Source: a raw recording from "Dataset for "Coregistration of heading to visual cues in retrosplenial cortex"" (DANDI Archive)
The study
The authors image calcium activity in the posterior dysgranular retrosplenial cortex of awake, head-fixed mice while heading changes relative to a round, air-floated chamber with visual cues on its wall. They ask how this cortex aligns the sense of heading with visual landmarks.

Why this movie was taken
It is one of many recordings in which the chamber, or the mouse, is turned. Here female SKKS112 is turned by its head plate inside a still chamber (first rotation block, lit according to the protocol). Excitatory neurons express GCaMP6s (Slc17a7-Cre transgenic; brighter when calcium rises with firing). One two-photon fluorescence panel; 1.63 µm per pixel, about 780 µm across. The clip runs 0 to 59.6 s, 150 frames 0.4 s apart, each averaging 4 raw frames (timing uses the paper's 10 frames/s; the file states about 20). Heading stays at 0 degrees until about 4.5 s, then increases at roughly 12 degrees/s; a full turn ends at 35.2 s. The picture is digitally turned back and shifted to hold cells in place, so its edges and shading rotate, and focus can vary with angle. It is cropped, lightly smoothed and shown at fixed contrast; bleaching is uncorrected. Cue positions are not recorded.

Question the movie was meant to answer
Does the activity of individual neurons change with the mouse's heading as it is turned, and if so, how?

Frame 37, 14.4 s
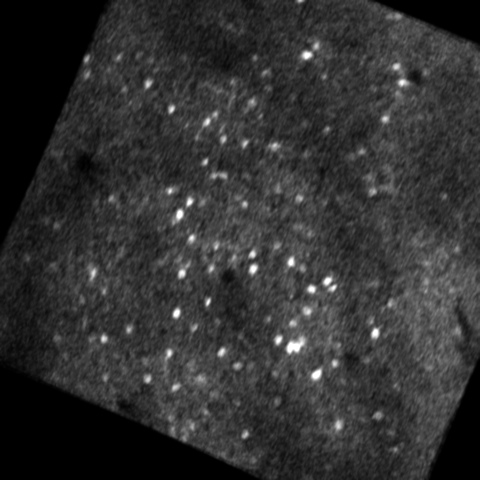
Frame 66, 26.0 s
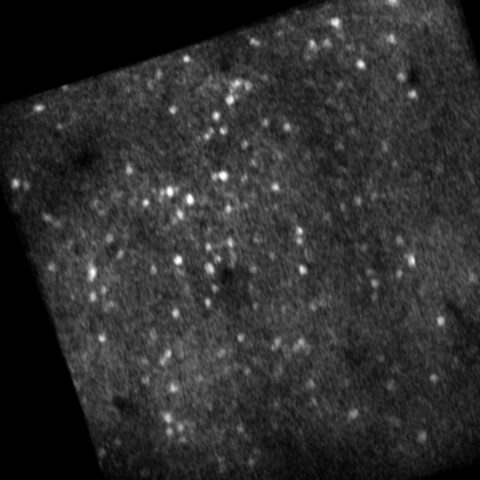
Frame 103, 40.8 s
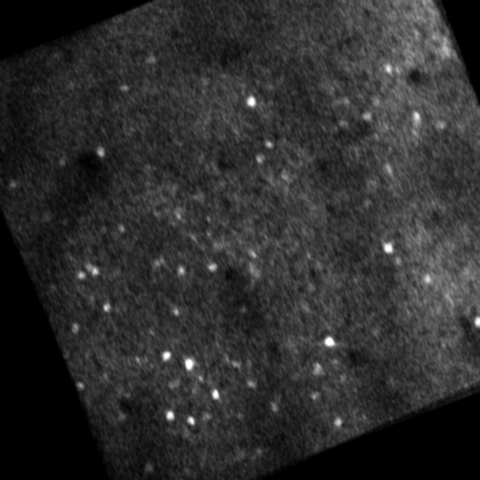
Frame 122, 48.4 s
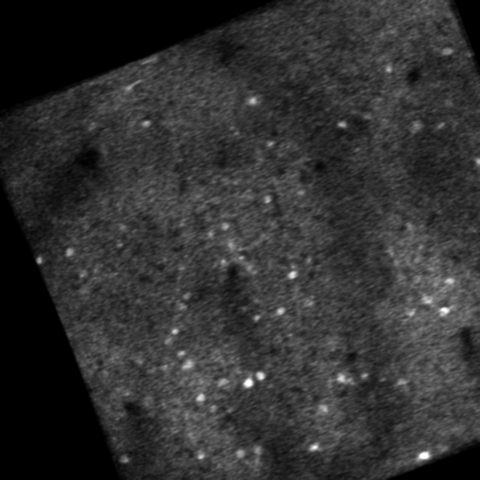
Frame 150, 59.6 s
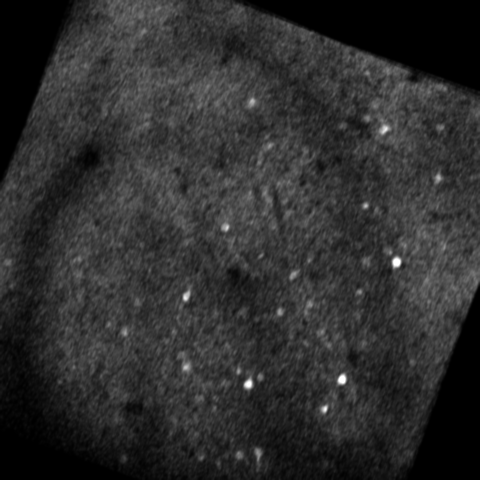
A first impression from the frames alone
Joint population switches recur at similar headings although the cells involved differ. The notes stress that identities do not recur with heading, but the timing of joint changes may. With a turn of about 30.7 s, the step at 14.0-14.4 s predicts 44.7-45.1 s, close to the exchange noted at 44.0-44.8 s. The entry of the lower group between 15.2 and 16.8 s predicts about 46-47.5 s, and a joint step came at 46.8-47.2 s. The loss near 26-27 s and recovery by 28.4-28.8 s predict about 57-59.5 s, when the field was sparse and then partly recovered. Inference: a heading-locked mechanical wobble rides on slower drift. A landmark- or vestibular-locked arousal or bracing movement at set headings is also possible. Either could create false heading tuning in single-cell traces. There are few events, and I matched them after seeing them.

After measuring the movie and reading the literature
Cell swaps follow image-plane changes, not heading
When this mouse was turned under the microscope, sets of visible brain cells swapped, most likely because the imaged plane kept shifting, and the swaps did not recur at the same headings on the next turn more often than chance predicts.

In this recording a mouse is turned under a fixed two-photon microscope and sets of retrosplenial neurons appear and vanish together. The first reader proposed that these joint switches fall at similar headings on both turns, perhaps from a heading-locked wobble.

The tests that would settle the cause, a depth stack, an activity-independent channel or a fixed slide, cannot be run here. The timing test can, and it came out against the claim. Step profiles on the two turns correlate at 0.11 (p=0.26), step peaks are no closer than chance (p=0.24), and 0 of 5 testable movies show a recurring profile. A planted profile of strength 0.5 was recovered in 90 of 100 runs, one of 0.35 in only 50, so a weak lock remains possible. A pooled bump near 141 degrees (p=0.057) and near-threshold peak matches in 714 and 718 are leads.

The switches themselves are real, largest at 28.4, 57.6 and 26.4 s; most of the reader's matched events are middling. Cells differ between turns: r=0.06 at the same heading.

A moving image plane is the best explanation. Visible cells retrace their order: 21-26 s runs back through 17-9 s. In a second recording of this mouse, 714, cells seen here at 34-56 s return in the same order at headings a median 42 degrees away. In this mouse the pattern turns over almost completely when the head is turned (2 of 2 movies, 5th-percentile r 0.01) but not when the chamber is turned (0.50). The picture's edges show a 57 µm sideways slip of the head at the largest switch, with tissue still registered, and irregular lateral motion predicts step size in 4 of 4 head-turned movies, weakly in two (rho 0.66, 0.54, 0.31, 0.28).

The evidence is not uniform. Anatomy steps with cells at r=0.95, but chamber-turned controls give 0.81 and 0.74, so that coupling is not specific. Using dark structures alone, only 5 of the 10 largest steps in the main movie have a strong anatomical counterpart, and 5 of 10 a strong lateral one. Some steps may be neural. In 642 frames look more alike at equal headings (0.53 against 0.21), so slow heading-locked focus may exist elsewhere.

Turnover, reversal and sideways slip are seen; axial direction and stick-slip are inferred. Frame averaging and derotation could blur or add small steps but not swap cell sets. The record already warns that focus varies with angle; axial-motion artefacts are known (PMC7318612). I found no axial correction in the paper text read. This is an artefact and does not test the published tuning.

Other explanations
(a) Heading-locked mechanical wobble on drift (first reader). For: lateral run-out is roughly once per turn; same-heading r exceeds opposite-heading r in 642 (0.53 against 0.21, 54 frames) and slightly in 718 (0.19 against 0.14); near-threshold peak results in 714 and 718. Against: lower in main (0.06 against 0.29) and 714 (0.14 against 0.18); 0 of 5 testable movies show a recurring step profile; the 26.8-28.4 s slip has no counterpart in 714 or on the part of turn 2 recorded, which ends near heading 280, so turn 2 hardly covers that heading. As contributor to slow focus 0.4; as cause of recurrent steps in main 0.2.
(b) Arousal, bracing or neural state at set headings. Against: reversible order across headings, no recurrence. For: about half of main's large steps lack a clear mechanical mark. 0.06 as main cause; untested without animal video.
(c) Genuine heading tuning. Against: r 0.06 at same heading, retracing pairs heading 246 with 52. Single tuned cells were not tested and are not excluded. 0.04 as main cause.
(d) De-rotation, averaging or display: 0.02 as main cause. Four raw frames are averaged, so sub-0.4 s order is lost; averaging and a fixed contrast cannot make different somata appear at different depths of vessel. Rotation resampling and cropping could add small steps near multiples of 90 deg; not separately tested on raw data.
(e) Bleaching: mean brightness does not fall steadily. 0.01.

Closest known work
Nearest opened: PMC7318612. Same: z-motion in awake two-photon imaging mimics activity change, measured against blood vessels. Differs: synaptic boutons, small displacements tied to locomotion, no head rotation; it says somata change little over a few microns. Left as new: only a measured example, in two head-turned movies of one mouse, of whole sets of somata swapping and retracing; no new principle. PMC10082791 (source, opened): same apparatus, no depth analysis found. PMC9518861 (not opened, abstract): motion artefacts resemble neural signals; two-channel correction. PMC8823706 (not opened, abstract): angular head velocity in retrosplenial cortex by single units, so no optical focus issue.

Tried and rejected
Anatomy-step coupling as proof of plane motion: demoted, because it is also present in chamber-turned controls. Isomap depth coordinate: scale dominated by 714, looked disconnected. Its heading correlations were high (714 turn 1 against 2 r=0.96, main 0.76, main against 714 0.74 and 0.63), which would favour a heading lock, but the 714 coordinate rises almost steadily with time, so monotonic drift alone gives this; not used. First square-edge fit: unstable near axis-aligned angles; replaced. Single-cell tuning was not analysed.

